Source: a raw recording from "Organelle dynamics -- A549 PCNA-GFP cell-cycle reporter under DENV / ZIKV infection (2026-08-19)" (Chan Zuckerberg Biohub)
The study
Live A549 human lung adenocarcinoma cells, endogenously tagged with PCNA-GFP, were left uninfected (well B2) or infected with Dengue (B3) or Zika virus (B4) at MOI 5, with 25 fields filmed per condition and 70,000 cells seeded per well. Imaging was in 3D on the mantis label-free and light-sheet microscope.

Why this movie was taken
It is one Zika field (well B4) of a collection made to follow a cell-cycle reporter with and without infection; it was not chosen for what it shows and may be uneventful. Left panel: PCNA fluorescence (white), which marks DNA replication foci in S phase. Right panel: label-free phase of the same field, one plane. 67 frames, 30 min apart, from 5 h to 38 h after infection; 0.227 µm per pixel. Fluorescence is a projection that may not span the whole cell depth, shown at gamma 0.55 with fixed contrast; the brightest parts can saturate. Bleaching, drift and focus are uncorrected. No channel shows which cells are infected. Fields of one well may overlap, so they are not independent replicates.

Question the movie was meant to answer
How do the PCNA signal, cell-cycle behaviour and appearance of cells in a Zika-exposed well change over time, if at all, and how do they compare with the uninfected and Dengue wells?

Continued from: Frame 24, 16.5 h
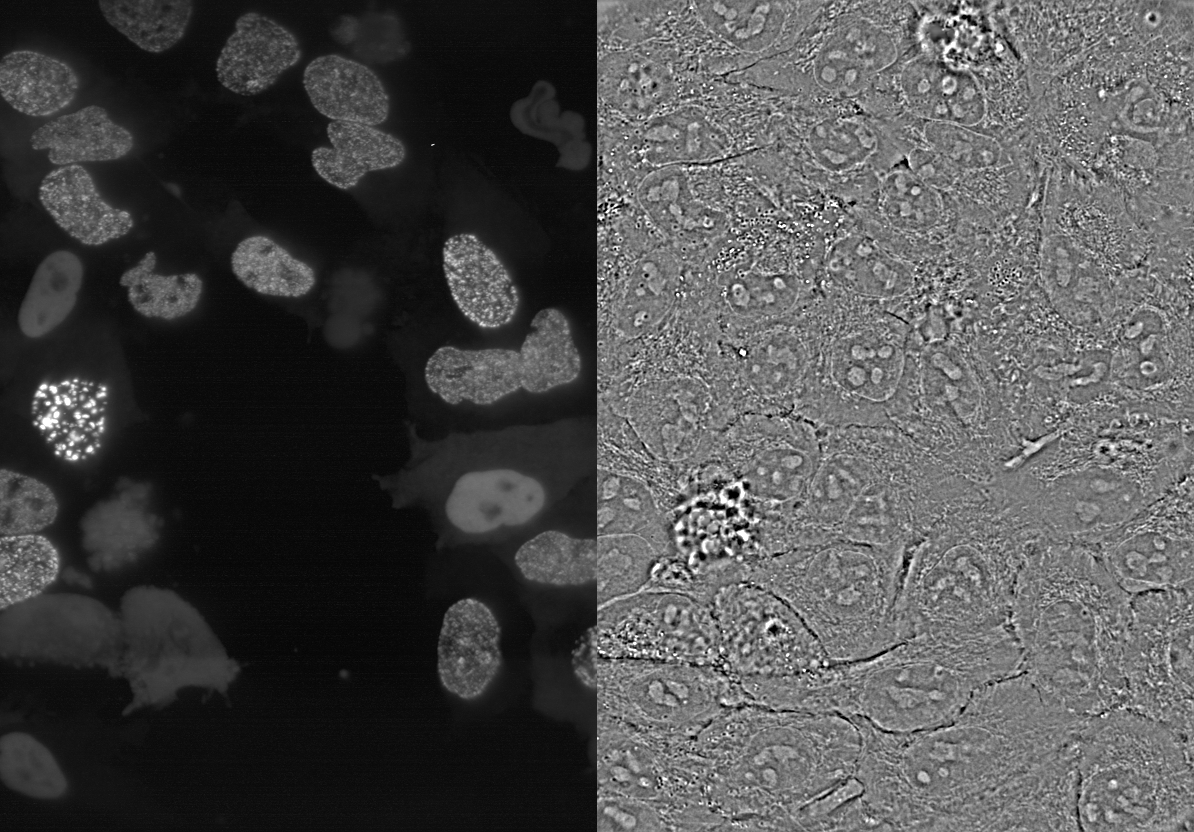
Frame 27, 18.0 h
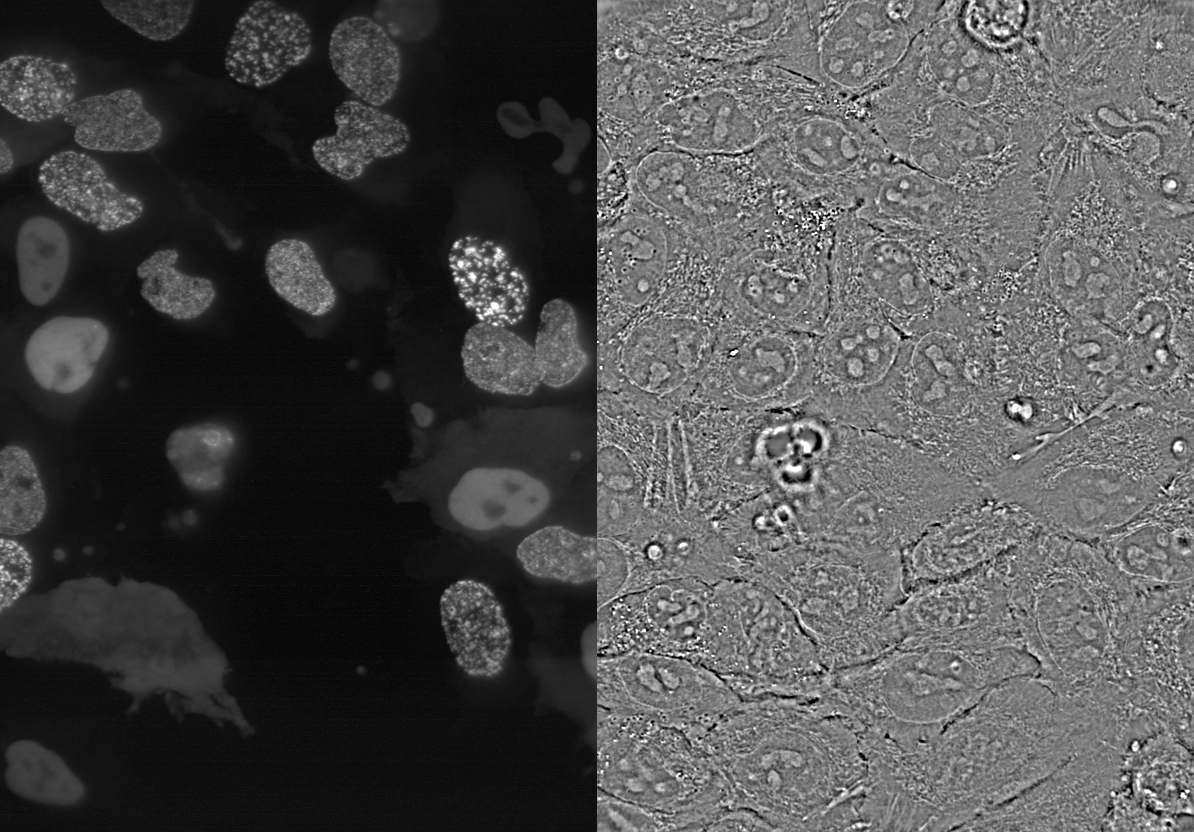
Another cell completes S phase. In the left-edge nucleus, PCNA held in intense late-replication clusters at 16.5 h is almost entirely diffuse by 17 h, with only a few specks left, mostly near the rim, and by 17.5 h none. The last forks therefore finished within about an hour, placing this cell in G2. The upper right nucleus moves toward that stage, its fine foci merging into large, bright clusters by 18 h.

Cells with little reporter also divide. Below the field centre, a nucleus loses definition by 17 h, two rounded daughters appear by 17.5 h and they flatten by 18 h; a cell near the lower right corner is round at 17.5 h and re-spreading at 18 h, probably also mitosis. The dying lower-left cell sheds PCNA-containing fragments and contracts into a compact remnant, supporting apoptosis.

The earlier lower-left daughters have nuclei with nucleoli in phase, yet PCNA remains largely cytoplasmic about 3 h after cleavage. The envelope has probably re-formed, so weak import or retention is likely. In Huh7 cells, Zika's NS2B3 protease degrades nuclear pore proteins (PMC7354628), but nothing here shows these cells are infected.

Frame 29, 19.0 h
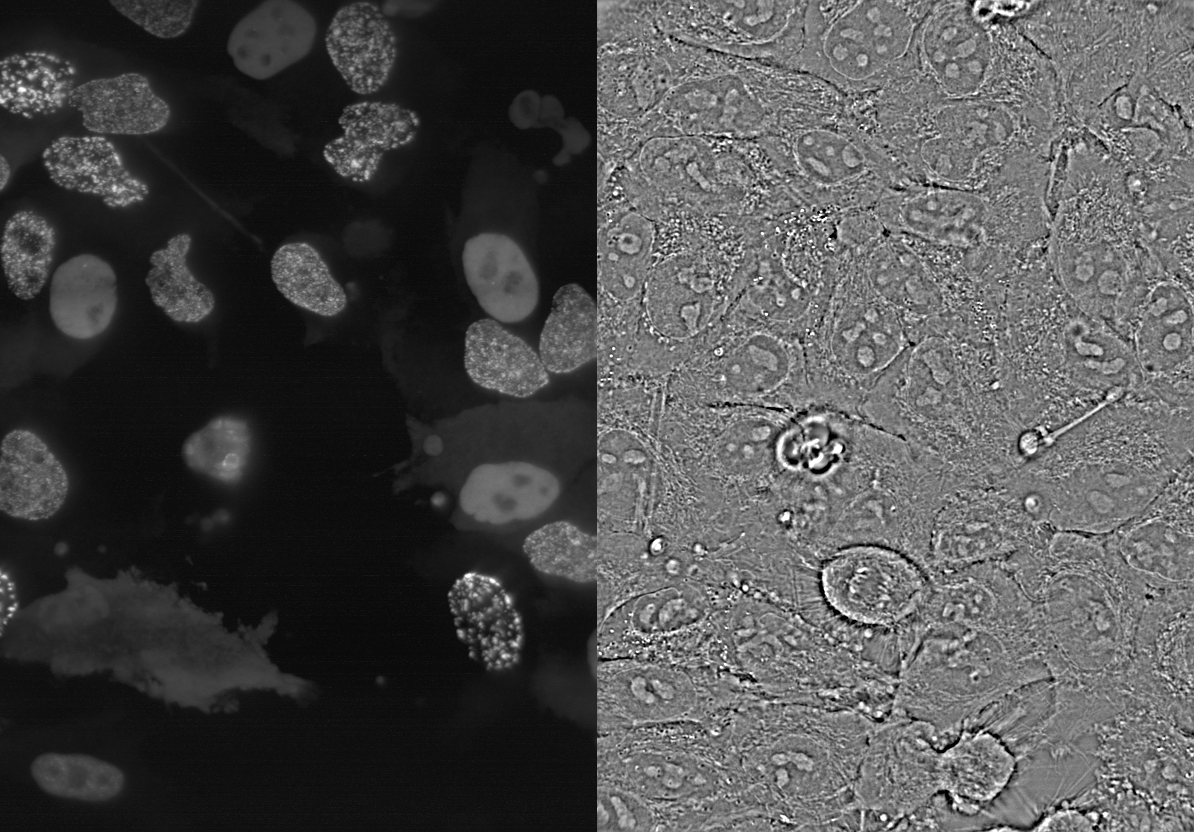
Two more cells finish S phase and enter G2. In the upper right nucleus, the intense late-replication clusters of 18 h dwindle to a few bright sites by 18.5 h and are gone by 19 h. The top nucleus follows the same course, so in both the last forks finish and PCNA returns to the soluble pool within about an hour. The lower right nucleus is now approaching this stage as its PCNA gathers into larger, brighter clusters. S-phase entry also continues: the dim upper-left-edge nucleus, diffuse through 18.5 h, is full of foci by 19 h. The neighbouring G2 cell stays diffuse, about 1.5 h after losing its foci.

Below the field centre, a reporter-negative cell rounds up by 19 h with its chromosomes in a central band, probably metaphase or early anaphase. Another cell near the lower edge rounds with blebs and retraction fibres; mitosis is likely, but early death is not excluded.

The lower-left daughters still hold much of their PCNA in the cytoplasm about 4 h after cleavage, though one nucleus is now faintly outlined by it, so recovery has begun but is slow.

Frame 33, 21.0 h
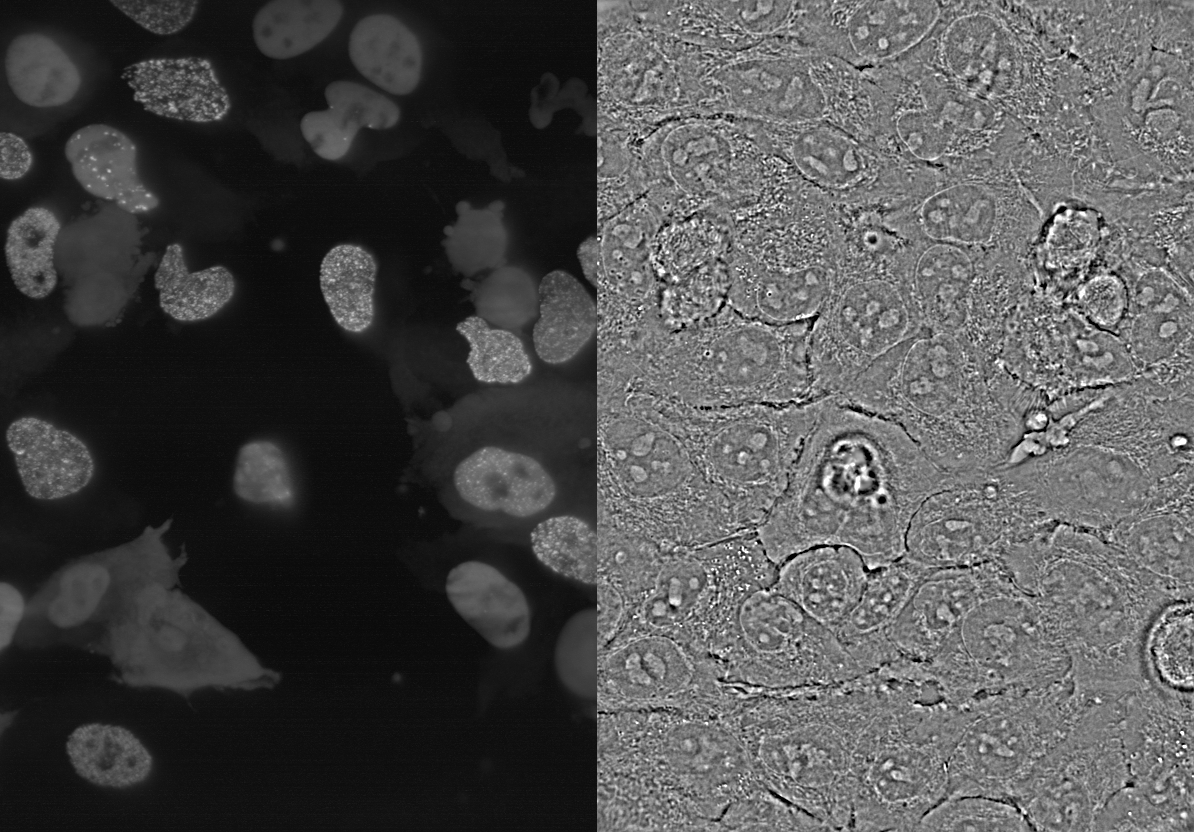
Cells across the field are leaving S phase, and two go on to divide. The left-edge cell, free of replication foci since 17.5 h, has rounded by 20.5 h with PCNA excluded from a central band, probably its metaphase plate, and is two joined daughters by 21 h. Its G2 thus lasted about 2.5–3.5 h. The right-hand G2 cell follows: PCNA fills a sphere at 20.5 h, then two unequal bodies, one blebbing, fitting cytokinesis, though a faulty exit is possible. A labelled right-edge cell is also round from 20.5 h.

The upper-left-corner and lower right nuclei lose almost all their late-replication foci by 20 h, and a top nucleus by 20.5 h. Two lobed nuclei go from intense clusters at 20.5 h to sparse specks at 21 h, so their shape did not block replication. The bright oval nucleus, diffuse since 5 h, gains its first foci at 21 h: it had spent at least 15.5 h in G1, not G2. The bottom-left nucleus entered S phase by 19.5 h.

One lower-left daughter's nucleus now clearly exceeds its cytoplasm in PCNA, and the other's only slightly, so import or retention is slow rather than abolished. The blebbed lower-edge cell flattened by 19.5 h, favouring mitosis over death.

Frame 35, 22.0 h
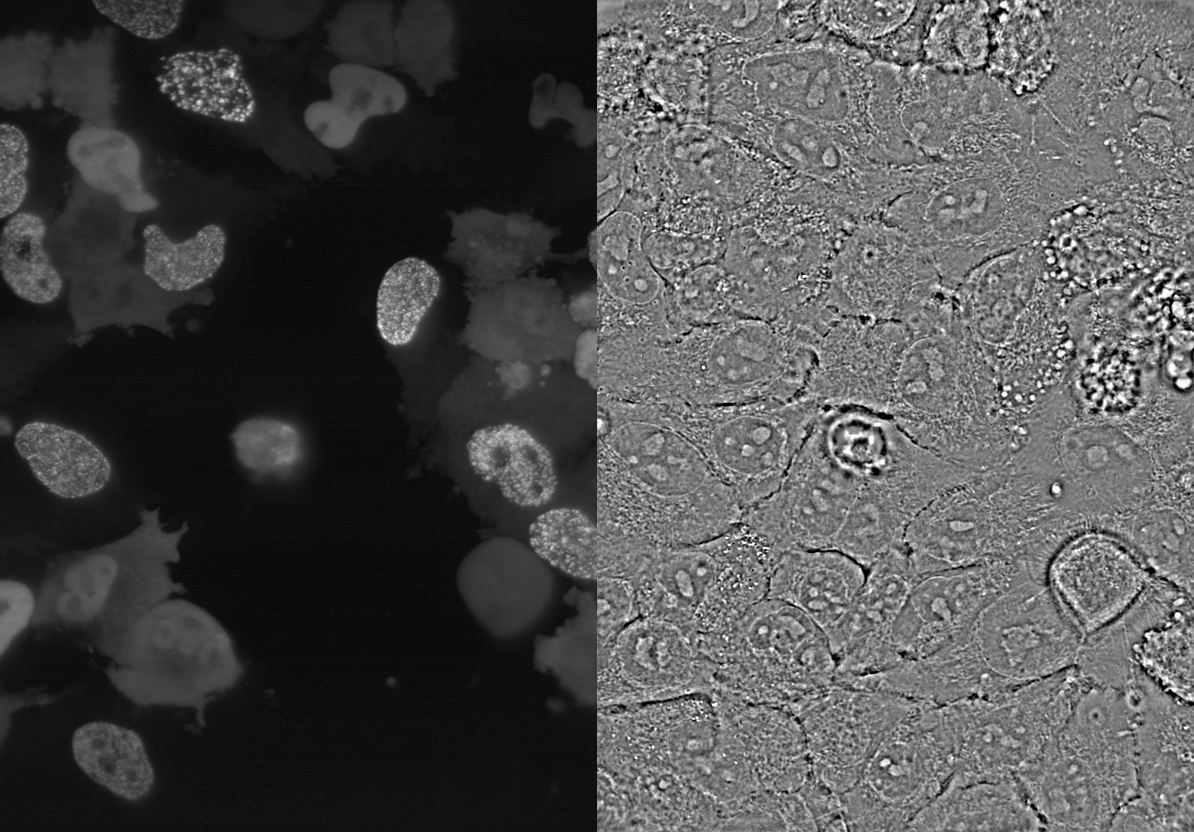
A wave of G2 cells reaches mitosis while at least one more cell dies. The upper-left-corner cell, free of replication foci since 20 h, rounds and releases PCNA by 21.5 h, a top cell retracts and does the same, and each is a pair of daughters by 22 h. The lower right cell, also in G2 since about 20 h, has rounded by 22 h with PCNA throughout, and a top-edge cell is probably following. The round right-edge cell re-spreads by 22 h, and near the field centre a reporter-negative cell holds a bar of chromosomes at 21.5 h. The earlier unequal bodies have spread into two similar flat cells, so cytokinesis was completed, although this does not show that their chromosomes separated cleanly.

Beside them, a notched nucleus full of foci at 21 h breaks into smooth PCNA-containing bodies by 21.5 h and a blebbed remnant by 22 h, fitting apoptosis from S phase. Its replicating neighbour at the right edge probably dies too, becoming compact bright bodies amid large blebs. A local or Zika-related trigger is possible but unproven.

Both lobed nuclei lose their last specks and enter G2. PCNA clusters enlarge in the upper nucleus as it nears late S.

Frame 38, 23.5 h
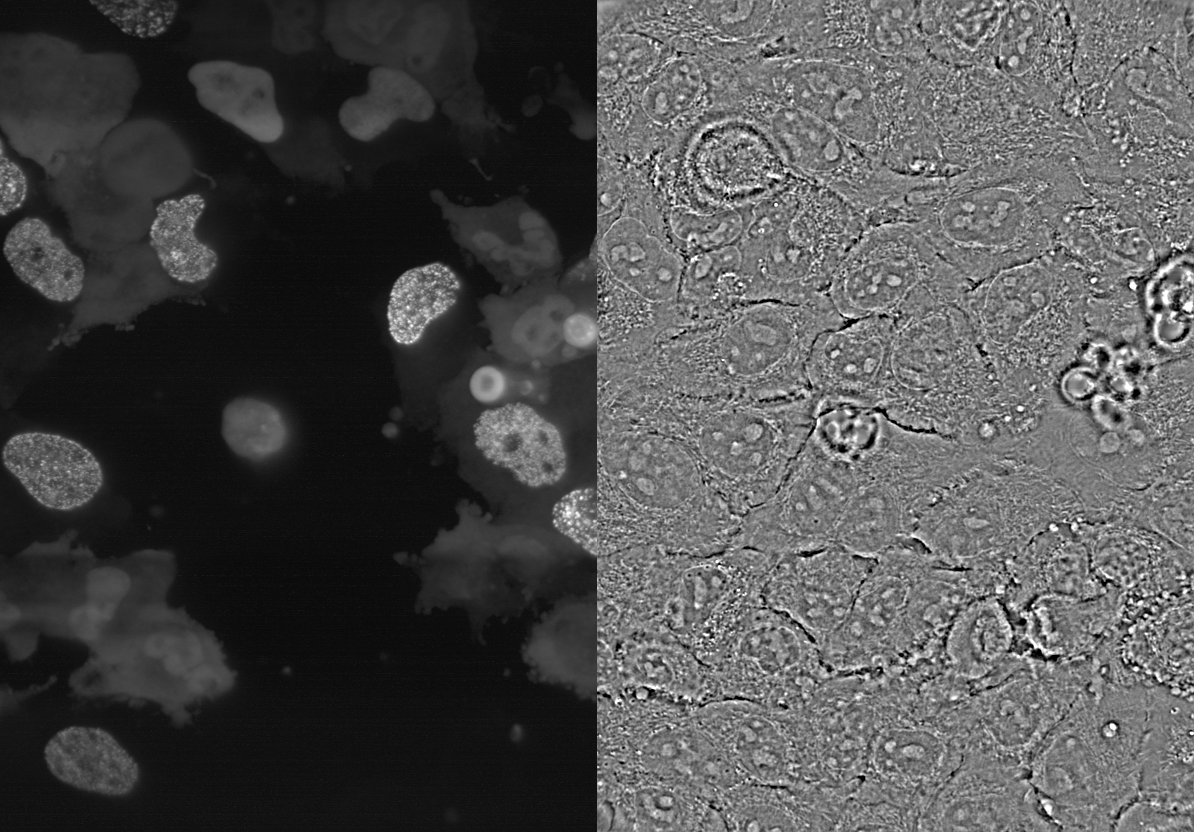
One of the lobed cells goes straight from a very short G2 into mitosis, so neither its nuclear shape nor a G2 checkpoint held it back. Its PCNA, free of replication foci by 22 h, is still nuclear at 22.5 h, fills a flat, angular cell body by 23 h and a sphere by 23.5 h. The envelope therefore opened before rounding finished, and G2 lasted about 1.5 h or less. The other lobed cell remains in G2.

The upper nucleus ends S phase: its large late clusters shrink to specks by 23 h and vanish by 23.5 h. The lower right cell cleaves by 22.5 h and its daughters flatten by 23 h; a reporter-negative cell beside them is two joined bodies at 23.5 h, so it divides as well.

The dying right-hand cell condenses into smooth PCNA-filled spheres amid blebs, supporting apoptosis. Beside it, the daughters born around 21 h regain visible nuclear PCNA by 23 h, although one nucleus is lobed. The left-edge daughters of the same age still have nuclei no brighter than their cytoplasm at 22.5 h, and the lower-left pair reaches only about 1.5–2-fold enrichment more than 8 h after birth. Recovery of nuclear PCNA therefore varies widely between families.

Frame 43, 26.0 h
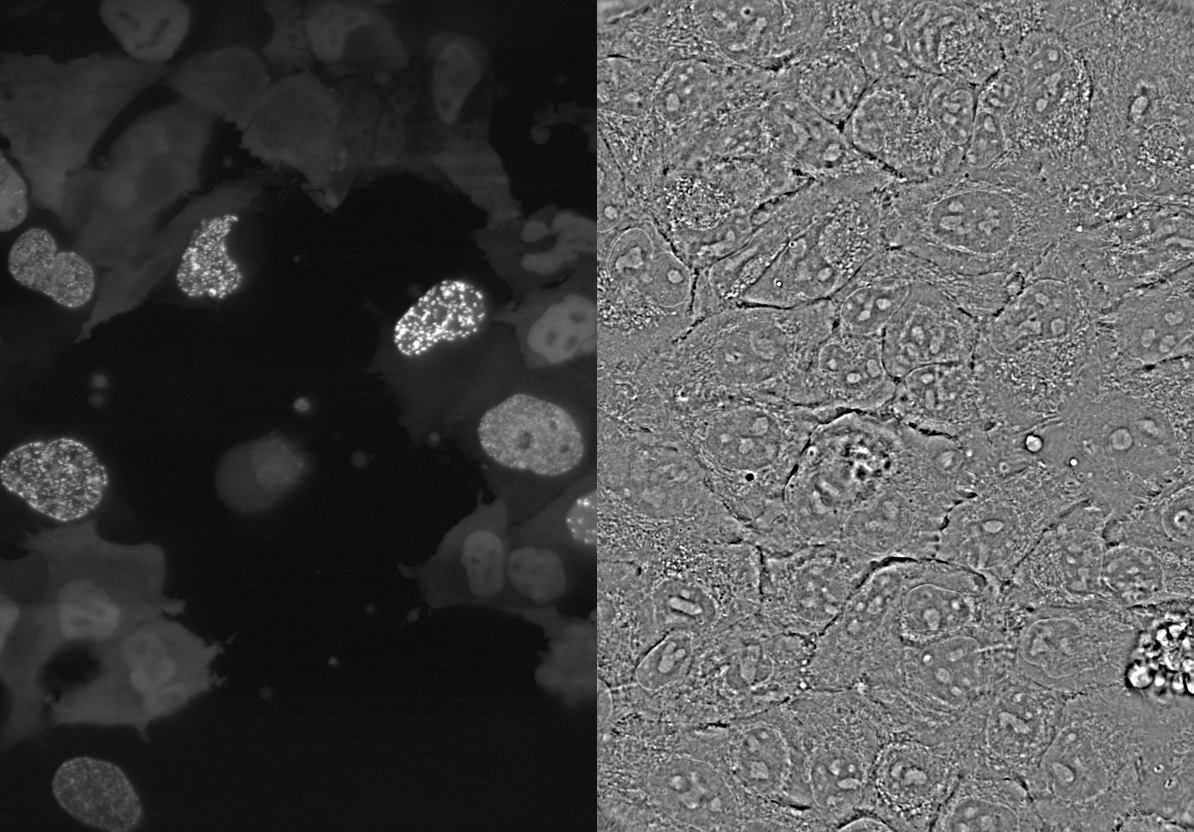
Three more G2 cells complete division in quick succession, while others finish S phase behind them. The lobed cell already rounded at 23.5 h cleaves by 24.5 h. The second lobed cell rounds by 24 h, about 2 h after losing its foci, and flattens from 24.5 h. The upper cell rounds by 24.5 h and is two bodies by 25 h, a G2 of about 1 h. Short G2 is therefore common here. A reporter-negative cell near the field centre also has condensed chromosomes at 24 h. In the top and left-edge nuclei, late clusters give way to almost wholly diffuse PCNA by 26 h, and the nucleus right of centre condenses its foci into bright late-S clusters.

The daughters born at 22.5 h show nuclear PCNA by 25 h, and about 2.5-fold enrichment soon after. The corner pair born at 22 h still shows none at 25.5 h. Of the 21 h pair on the right, one has a normal nucleus but the other's is in several lobes or pieces, so chromosome segregation or envelope re-formation may have been faulty.

The apoptotic spheres detach or disperse. A blebbed body at the right edge by 26 h carries no PCNA and overlies an intact labelled cell, so it is a reporter-poor cell dying there or settled debris.

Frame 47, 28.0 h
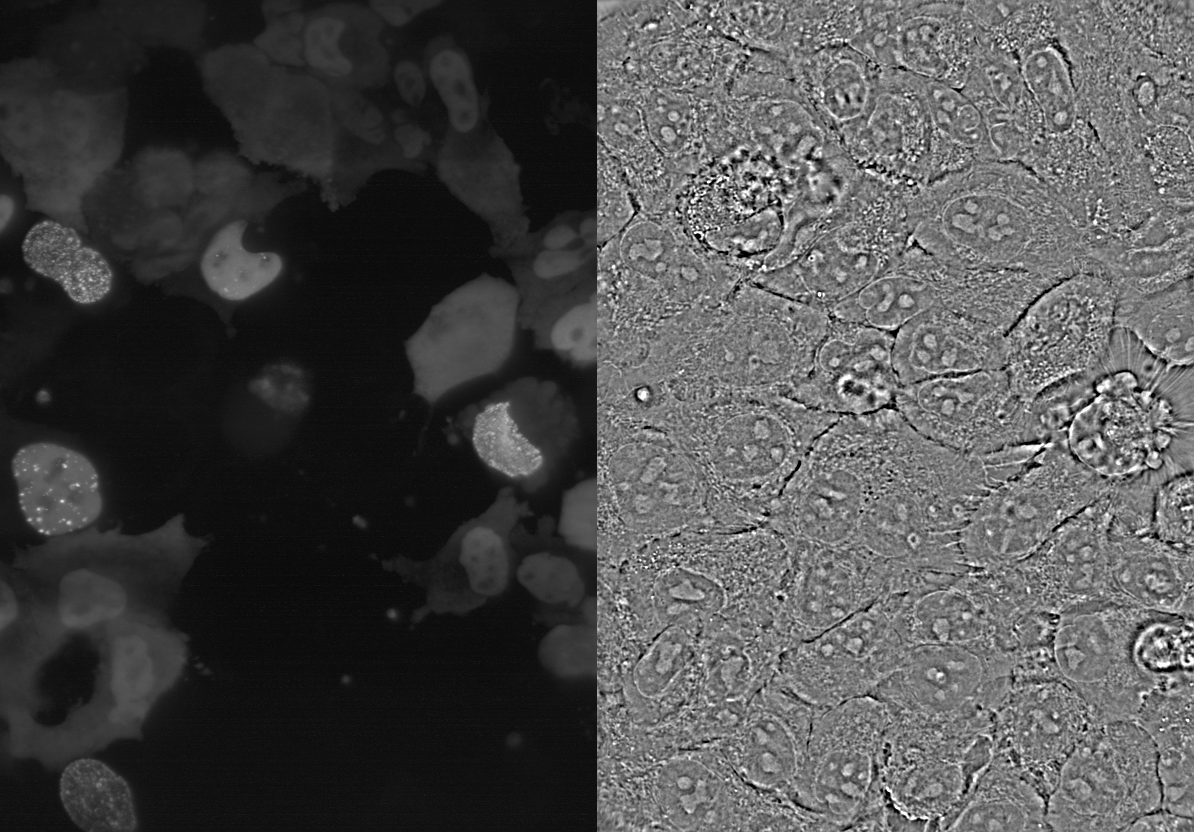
One cell goes from its last replication foci to mitosis with almost no G2, while its neighbour collapses during S phase. The nucleus right of centre carries large late-S clusters at 26.5 h, only rim and nucleolar-edge specks at 27 h, and diffuse PCNA at 27.5 h. By 28 h PCNA fills the angular cell body, so the envelope has opened after a G2 of about 1 h or less.

Just below, the large nucleus still shows fine replication foci at 27.5 h. By 28 h it is a shrunken crescent, with foci retained, in a blebbed, rounded cell held by retraction fibres. Mitosis would normally disperse this PCNA, so early apoptosis from S phase is likelier. This is the bright oval nucleus that entered S phase only at 21 h after a long G1. Zika is a possible cause but unproven.

The notched upper-left and left-edge nuclei drop from bright clusters to sparse specks by 28 h, nearing G2. A right-edge cell, free of foci since 26.5 h, has probably entered mitosis, and the top-edge cell, free of foci since 26 h, is round and blebbed at 27.5 h and flat by 28 h, probably after dividing. A weakly labelled upper-left cell accumulates dark granules from 27 h, suggesting death or engulfed debris.

